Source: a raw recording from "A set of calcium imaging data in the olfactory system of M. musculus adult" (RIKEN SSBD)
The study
In vivo two-photon GCaMP imaging (variant not recorded) of sensory neurons, their axon terminals in glomeruli, and mitral/tufted cells, comparing activity during nasal airflow and during odors at several dilutions.

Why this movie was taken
It is one trial of a series pairing valeraldehyde or benzaldehyde (1:100) with periodic or continuous nasal airflow. Here, valeraldehyde with periodic airflow, one artificial sniff per 0.6 s; odor and airflow are inferred from labels (airflow also from the series' signals). Target: olfactory bulb mitral/tufted cells, inferred to be dendrites in glomeruli; no structure is labelled. Both panels show the same 509 x 24 µm strip, 0.66 µm per pixel. Top: fluorescence (gray), fixed contrast, lightly smoothed. Bottom: dF/F against the 47-52 s mean, 4 µm blur: black no change; red, yellow, white +30, +80, +150% or more; blue -25%, cyan -50%. Detector offset not subtracted. 207 frames, 0.106 s apart, each the mean of 3 scans, cover 47.0-68.8 s of a 76 s recording. Stimulus times are unrecorded; onset near 54 s is inferred from other sampled trials of the series. No motion or bleaching correction, so shifts or drift can mimic signal. The trial was not selected for its content and may be uneventful.

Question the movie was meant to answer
Does fluorescence along the strip change with the airflow cycle or around the inferred odor time, and if so where, when and in which direction?

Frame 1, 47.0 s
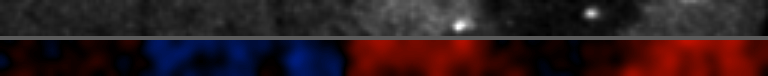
Mitral and tufted cells are the output neurons of the olfactory bulb. Each usually sends one apical dendrite into a single glomerulus, where axons of sensory neurons sharing one odorant receptor excite it with glutamate, while periglomerular and other local interneurons shape or suppress that drive. Calcium entering the active dendrites brightens GCaMP. Sensory neurons can also respond to the mechanical push of air: in other work, airflow alone drove sensory axons in about half of all glomeruli, with strengths that differed between them [PMC13116878]. The experiment asks how valeraldehyde alters activity already paced by an artificial sniff every 0.6 s.

The strip probably crosses several glomeruli: two brighter, finely textured patches of neuropil flank a dim gap, which could be weakly labelled neuropil, interglomerular tissue or a vessel. Beyond the first patch lie three dimmer segments divided by faint dark borders: a first, a second, and one directly beside the patch. The two compact bright spots could be small cell bodies or dendrites cut across.

Now, about 7 s before the inferred odor onset, the network is not quite uniform. Calcium in the two brighter patches is roughly 13-17% above their own pre-odor means, the second segment and the one beside the patch sit about 5-7% below, and the gap is near zero. This fits glomeruli caught at different phases of an airflow rhythm, but one frame cannot exclude slow drift or tissue movement.

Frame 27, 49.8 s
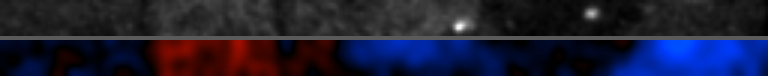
Mitral and tufted cells in the glomeruli are swinging through activity cycles before any odor is expected. Calcium in both brighter patches peaks at 47.5, 48.1, 48.7 and 49.3 s, about 28-36% above the mean in the first patch, and falls to about 25% below between peaks. The 0.6 s spacing is that of the artificial sniff, so each airflow pulse probably drives sensory axons to excite the dendrites, and the low values are simply the troughs between pulses.

The second dim segment, probably another glomerulus, runs roughly opposite and more weakly, by about 8% either way, through delayed input or local inhibition. The two patches are also slightly out of step: at 47.4 and again at 49.8 s the patch before the gap is already rising while the one beyond it is still behind, a lag of a few hundredths of a second on average.

These reversals exclude slow drift, and the compact spots hold their positions, so tissue movement is unlikely.

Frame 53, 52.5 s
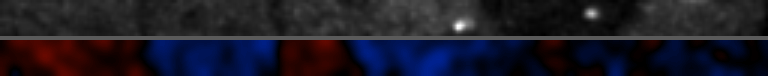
Mitral and tufted cell dendrites keep cycling before the inferred odor onset, and more than two glomeruli contribute. The first brighter patch peaks at 49.9, 50.5, 51.1, 51.7 and 52.3 s, each time about 30% above its mean, with the patch beyond the gap close behind at 22-29%. Calcium rises from trough to peak in about 0.2 s and takes 0.3-0.4 s to fall, as expected of brief synaptic drive followed by calcium and indicator clearance.

The dimmer segments each have their own timing. The first dim segment ripples by only about 4% and peaks roughly 0.13 s after the first patch. The second dim segment swings by about 8% and peaks roughly 0.2 s before the patch, in its trough. The segment beside the patch shows no reliable pulse, so its receptor is probably little moved by air. At 52.5 s this leaves the second dim segment slightly low while the first is slightly raised.

Probably each glomerulus has its own receptor input, with local inhibition adjusting timing. The gap stays within a few percent of its mean, arguing against a field-wide artifact.

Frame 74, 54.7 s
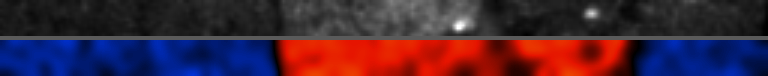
Valeraldehyde has probably just reached the epithelium, and the bulb adds a new spatial pattern to its airflow rhythm. Mitral and tufted cells were still cycling normally through 54.4 s, with matching troughs at 53.2 and 54.4 s. The next sniff is different. The first brighter patch fires its largest pulse so far, about 60% above its mean at 54.6 s instead of 30%. The segment beside it, silent under airflow alone, climbs through 54.5 s to about 33% by 54.7 s, and the former gap jumps to about 30%.

In the same sniff, the patch beyond the gap largely fails to fire: it stays 12-26% below its mean where each earlier pulse took it some 25% above. The first two dim segments settle about 13% below their means. Excitation and suppression thus begin within about 0.1-0.2 s of each other. The likely cause is odor-driven sensory input to some glomeruli, with local inhibition or reduced receptor drive in others. Opposite changes argue against movement or drift.

The gap responds as a unit, so it is probably weakly labelled glomerular neuropil, not a vessel; its compact spot shows less proportional change.

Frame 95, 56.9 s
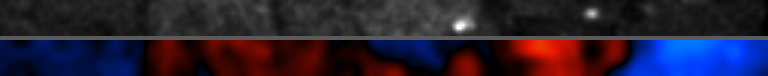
Valeraldehyde has probably divided neighboring glomeruli into different response types without stopping the airflow rhythm. In the segment beside the first brighter patch, mitral/tufted calcium climbs to about 80% above its mean at 54.9 s, sags only to about 60% in the sniff trough and peaks at 90-95% at 55.4 s. It then steps down sniff by sniff, with pulses near 70% at 55.9 s and 50% at 56.6 s and deepening troughs, to about 13% by 56.9 s. Receptor-driven input probably spans the whole sniff at first, then adaptation or inhibition curtails it. The former gap pulses too, between about 7% and 35% above its mean. Both peak roughly 0.1 s after the first patch.

That patch still swings from 20-30% below its mean to 40% above (55.9, 56.5 s), somewhat higher than before, so it probably gains some odor drive on top of the sniff.

The patch beyond the gap keeps its troughs but loses most of each peak, cresting from 55.9 s at 6-9% below its mean. Lateral inhibition could cause this, though reduced sensory input is possible. The first dim segment stays 7-14% below its mean with almost no rhythm, while the second recovers its pulses from an early dip.

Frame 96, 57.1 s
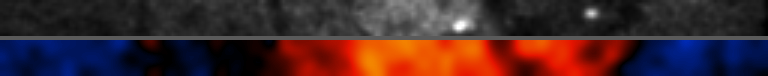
Valeraldehyde has probably not uncoupled the first brighter patch from the nose: one more airflow pulse appears to drive its mitral/tufted dendrites from about their mean to 46% above it within 0.1 s. Its high states at 55.9, 56.5 and 57.1 s are 0.6 s apart, matching the artificial sniff. Such a fast, whole-patch rise fits synchronous glutamate release from many sensory axons; the steady position of the compact spots argues against movement.

The neighbors keep their own responses. Calcium in the adjoining segment, past its 55.4 s peak, is only starting to rise, from 7% to 18%, as expected of a glomerulus that pulses slightly behind the patch. The second dim segment falls to baseline as the patch rises, supporting its earlier phase, whether set by sensory input or local inhibition. The former gap rises a little, to just under 30%. The patch beyond it recovers from about 26% to 9% below its mean: sniff input still arrives, but each pulse is much smaller than before the odor.

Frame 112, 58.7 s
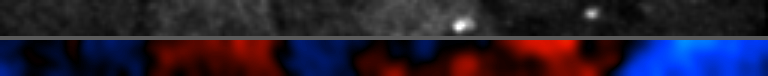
Valeraldehyde has probably left these glomeruli locked to the sniff but firing their mitral/tufted dendrites in sequence. The segment beside the first brighter patch alternates clearly: its calcium peaks at 57.3, 57.8 and 58.4 s, each time lower, at about 42%, 35% and 24% above its mean, with returns to near baseline between, ending about 8% below at 58.7 s. The steady part of its response is thus fading while the pulses persist. The patch peaks at 57.1, 57.7 and 58.2 s, so the segment follows it by roughly 0.1 s. Receptors with slower or weaker odor drive could cause this lag, as could local inhibition.

The second dim segment is not simply opposite to the patch: it peaks at 57.5, 58.1 and 58.7 s, just before the patch's next rise. The first dim segment stays a few percent below its mean, its rhythm still nearly lost.

The former gap pulses between about 17% and 37% above its mean, in step with the adjoining segment. The patch beyond swings only from about 9% to 29% below, suggesting sustained excitation beside sustained suppression.

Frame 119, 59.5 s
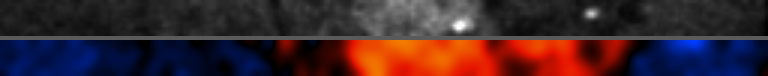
Valeraldehyde probably leaves mitral/tufted dendrites in these glomeruli paced by the same sniff but active at different phases, and one cycle now shows the order. Calcium in the first brighter patch peaks at 58.9 s about 48% above its mean, falls to roughly 24% below by 59.3 s, then jumps to about 27% above within some 0.1 s and peaks again near 43% at 59.5 s. This fast rise fits synchronous sensory drive; the slower fall fits calcium clearance, perhaps hastened by inhibition. The peaks remain higher than the roughly 30% of the odor-free rhythm, so odor probably adds to the sniff drive here.

The adjoining segment stays raised by about 10% through 59.1 s while the patch is already falling, confirming its lag. The second dim segment is highest at 59.3 s, in the patch's trough, and subsides as the patch fires; early input or rebound from inhibition could produce this.

The former gap climbs to about 37% at 59.1 s, after the patch, then falls to about 19%. The patch beyond also cycles, from roughly 10% to 29% below its mean, so suppression shrinks its pulses without abolishing its rhythm.

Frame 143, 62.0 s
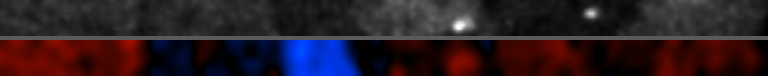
Valeraldehyde is probably leaving the epithelium, because between 60.4 and 60.8 s the mitral/tufted dendrites exchange their odor pattern for a different one. In the patch beyond the gap, calcium rises from about 28% below its mean at 60.4 s to 24% above at 60.7 s, its first full pulse since the odor response began, and it then pulses normally. Sniff input had persisted, and the suppression lifts within one sniff.

The first dim segment, held below its mean throughout the odor, rebounds to about 20% above at 60.9 s, more than any of its pre-odor peaks. It then regains its rhythm on a baseline that declines over the next second. Release from inhibition, with rebound firing, could explain this. The former gap declines more gradually, from about 30% to 5-10% above its mean, consistent with loss of odor drive.

The segment beside the first brighter patch, earlier the most strongly excited, does the reverse: its last odor pulse comes at 60.1 s, and it lies 22-28% below its mean from 60.8 to 62.0 s. Those samples span two sniffs, so this is not one trough. Adapted sensory axons, presynaptic inhibition or a dendritic afterhyperpolarization could silence it.

The first brighter patch still pulses, but its peaks drop from about 43% at 60.0 s to 26-30%, near their pre-odor size. Airflow pacing therefore outlasts the inferred odor.

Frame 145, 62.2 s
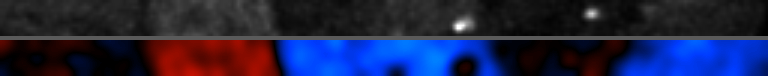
Mitral/tufted dendrites in these glomeruli are passing from one sniff phase to the next, so the order of firing survives after the odor has probably gone. Within 0.2 s, calcium in the first brighter patch falls from near its mean to about 27% below it, 0.6 s after its last trough. The patch beyond the gap drops with it, from about 7% above to 23% below. This is almost as low as during the odor, but now it is the trough of a full swing rather than sustained suppression. Calcium clearance after synaptic drive ends probably causes both falls, perhaps hastened by inhibition.

Meanwhile the first dim segment declines to baseline as the second climbs to about 17% above, again peaking in the patch's trough as at 59.3 s. This handover probably reflects different input timing.

The segment between the second and the patch stays 23-27% below its mean as its neighbors move in opposite directions, supporting lasting post-odor suppression confined to that glomerulus.

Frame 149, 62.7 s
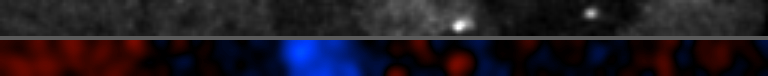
Airflow, probably without odor by now, drives another full cycle through mitral/tufted dendrites. Between 62.2 and 62.5 s, calcium in the first brighter patch climbs from about 27% below its mean to 35% above, then returns near its mean by 62.7 s, so its sniff response is fully intact. The patch beyond the gap starts slightly later, still about 13% below its mean at 62.3 s when the first has already reached its mean, and reaches about 22% above at 62.5 s. Sniff drive there is strong again after the odor.

The second dim segment fades as the patches fire, and the first dim segment rises to almost 10% as they fall. Different input timing or local inhibition could set this order. The former gap rises by less than 10%.

The segment beside the first patch stays 16-25% below its mean through this cycle, with at most a faint lift as the patch fires. Its dendrites probably receive too little drive, from adapted axons or presynaptic inhibition.

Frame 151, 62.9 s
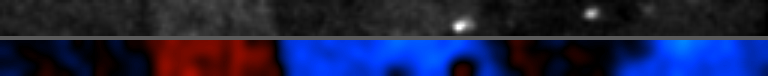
The airflow rhythm carries the mitral/tufted dendrites into their next trough, repeating the 62.2 s arrangement about one sniff later. In the first brighter patch, calcium falls from its mean to about 18% below within 0.1 s, then more slowly to 24% below. The patch beyond the gap falls nearly in parallel, to about 14% and then 25% below, slightly behind as it was on the rise. Synaptic drive has probably ended in both, leaving calcium clearance and perhaps inhibition to lower the signal.

The first dim segment drops from nearly 10% above its mean to its mean as the second climbs to about 14%. The cycle thus has at least three steps: patches, first dim segment, second dim segment. Simple alternation between two mutually inhibiting groups would not give this, so staggered sensory input is probably involved, with inhibition sharpening it.

The segment beside the first patch remains 20-23% below its mean right up to its sharp border with the active second segment, so its post-odor suppression has now been seen across about 2 s.

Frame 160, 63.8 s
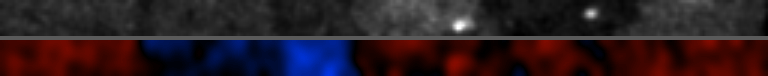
Airflow now drives the mitral/tufted dendrites through two nearly identical cycles, suggesting that most of these glomeruli have settled back into an odor-free rhythm. Both bright patches go from about 23-25% below their means to peaks about one sniff apart, at 63.1 and 63.6-63.7 s. The first patch reaches about 31% above its mean, as before the odor, and the one beyond the gap about 21%. Each rise fits within two samples, while the fall takes roughly 0.3-0.4 s, as expected of brief synchronous synaptic input followed by calcium and indicator clearance.

The first dim segment again follows the patches, raised by about 10% at 63.2-63.3 and 63.8 s, and the second peaks at 63.5 s in their trough. This order is therefore stable, probably set by input timing.

The segment beside the first patch is still 13-23% below its mean, though a little less than at 62 s. It ripples weakly, least suppressed as the patch fires, through faint sniff drive or light from its bright neighbor. Its suppression thus outlasts recovery elsewhere.

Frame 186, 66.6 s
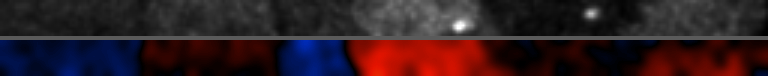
Airflow keeps the mitral/tufted dendrites firing in the same order about four to six seconds after the odor pattern ended, so the sniff rhythm has probably re-established itself. States three sniffs apart nearly repeat. At 63.8 and 65.6 s, the first dim segment is 6-10% above its mean as the first brighter patch falls. At 64.8 and 66.6 s, the second dim segment is slightly raised and the first low, as the patch is already about 20-25% up. The patch beyond the gap has reached only about 8-9% then, supporting its later start and thus staggered sensory input. Both patches still swing fully, to about 34% and 26% above their means at 64.2 s and 21-24% below at 65.2 s.

The former gap is within about 10% of its mean, as expected once odor drive ends. The segment beside the first patch is still 7-18% below, extending its suppression to about 6 s, but it is slowly recovering, from about 25% below at 62 s to about 11% averaged over recent sniffs. Its small ripple is in step with the patch and fades away from their shared border, so it is probably mostly light from the patch. Adapted axons or fading presynaptic inhibition remain possible causes.

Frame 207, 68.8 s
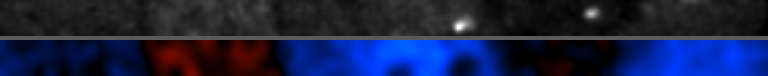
Airflow keeps mitral/tufted dendrites cycling to the end of the movie, with the whole glomerular order intact about 8 s after the odor pattern ended. States at 66.6 and 68.4 s, three sniffs apart, match closely. The second dim segment is raised in the trough at 68.8 s. At 67.7 s the first brighter patch is already about 9% above its mean while the patch beyond the gap, also rising, is still 6% below. Both are 20-25% up at 67.3 s, just past their peaks, and the first dim segment remains slightly raised as they fall at 66.9 and 68.1 s. Such stable lags suggest fixed differences in sensory input timing, perhaps sharpened by inhibition.

The segment beside the first patch is still 5-15% below its mean in every sample, but less than the 25% seen soon after the odor pattern ended, so its suppression is wearing off over several seconds and its dendrites still lack a clear pulse. Adapted axons or lasting presynaptic inhibition fit, though local drift could contribute to this slow offset. The compact spot inside the first patch falls only about 5% below its mean as surrounding dendrites fall 25% below theirs, so it is probably a mostly quiet soma or process, or autofluorescence, seen through pulsing neuropil.

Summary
Mitral and tufted cell dendrites receive glutamate from sensory axons in glomeruli, while local interneurons adjust that drive; GCaMP reports the resulting calcium. From 47 to 54.4 s, neighboring segments, probably separate glomeruli, cycled with the 0.6 s artificial sniff. Two brighter patches swung from about 25% below to 25-30% above their means, rising quickly and falling more slowly. The first two dim segments pulsed weakly at other phases; the one beside the first patch and the gap hardly pulsed.

From 54.5 s, probably as valeraldehyde arrived, the pattern split. The first patch fired one pulse of about 60% and then kept its rhythm with peaks near 44%. The segment beside it reached 90-95% at 55.4 s, then faded while pulsing about 0.1 s behind the patch. The weakly labelled former gap pulsed on a raised baseline. The patch beyond it lost most of each pulse, and the first dim segment fell about 13% and nearly lost its rhythm.

Between 60.4 and 60.8 s this pattern ended. The patch beyond the gap regained full pulses, the first dim segment rebounded to about 20% above its mean, and the previously excited segment dropped 25% below, recovering only partly by 68.8 s.

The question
Yes, in both directions. The 0.6 s rhythm is visible in consecutive peaks throughout; it is absent before the odor in the continuous-airflow trial of the series (116), so pulsed airflow probably drives it. Around the inferred odor time, the segment beside the first patch and the former gap rise from 54.5-54.7 s, while the patch beyond and the first dim segment fall; this reverses by 60.8 s. A second trial labelled with the same conditions (119) repeats the pattern with nearly the same timing, and the benzaldehyde trials (114, 115) give a different one, so the switch probably depends on the odor. Local, opposite changes and stable landmarks argue against movement or bleaching. Airflow and odor times remain inferred, and no odor-free trial was available for comparison.

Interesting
1. The segment most excited early in the odor falls to 25% below its mean afterward and recovers over roughly 4-6 s, without a clear pulse of its own. The replicate does the same, so slow drift is unlikely. Adapted axons, presynaptic inhibition or dendritic afterhyperpolarization could explain it; habituation after much longer odor exposure has been traced to sensory neurons [PMC4585128]. Confidence is good for the effect, low for the cause. Imaging axon terminals and dendrites together, with GABA-B blockade, would separate these.

2. Glomeruli fire in at least three steps per sniff: patches, the first dim segment about 0.13 s later, the second about 0.4 s later. The order is the same before and after the odor, suggesting fixed input delays, perhaps sharpened by inhibition. Confidence is good for the order, low for the mechanism. Faster imaging, varied sniff rates and local GABA-A blockade would test it.

3. In the patch beyond the gap, odor cuts the peaks from about 25% above to 10% below the mean but leaves the troughs nearly unchanged, so each sniff pulse shrinks by more than half. With continuous airflow, valeraldehyde hardly lowers this patch's mean, as if the odor mainly removes airflow-driven activity. Confidence is good for the shrinkage; inhibition and weaker sensory input are both possible, and the unsubtracted detector offset distorts amplitudes. Strong lateral inhibition comes from few surrounding glomeruli [PMC6367436]. Terminal imaging, with interneurons silenced, would distinguish them.

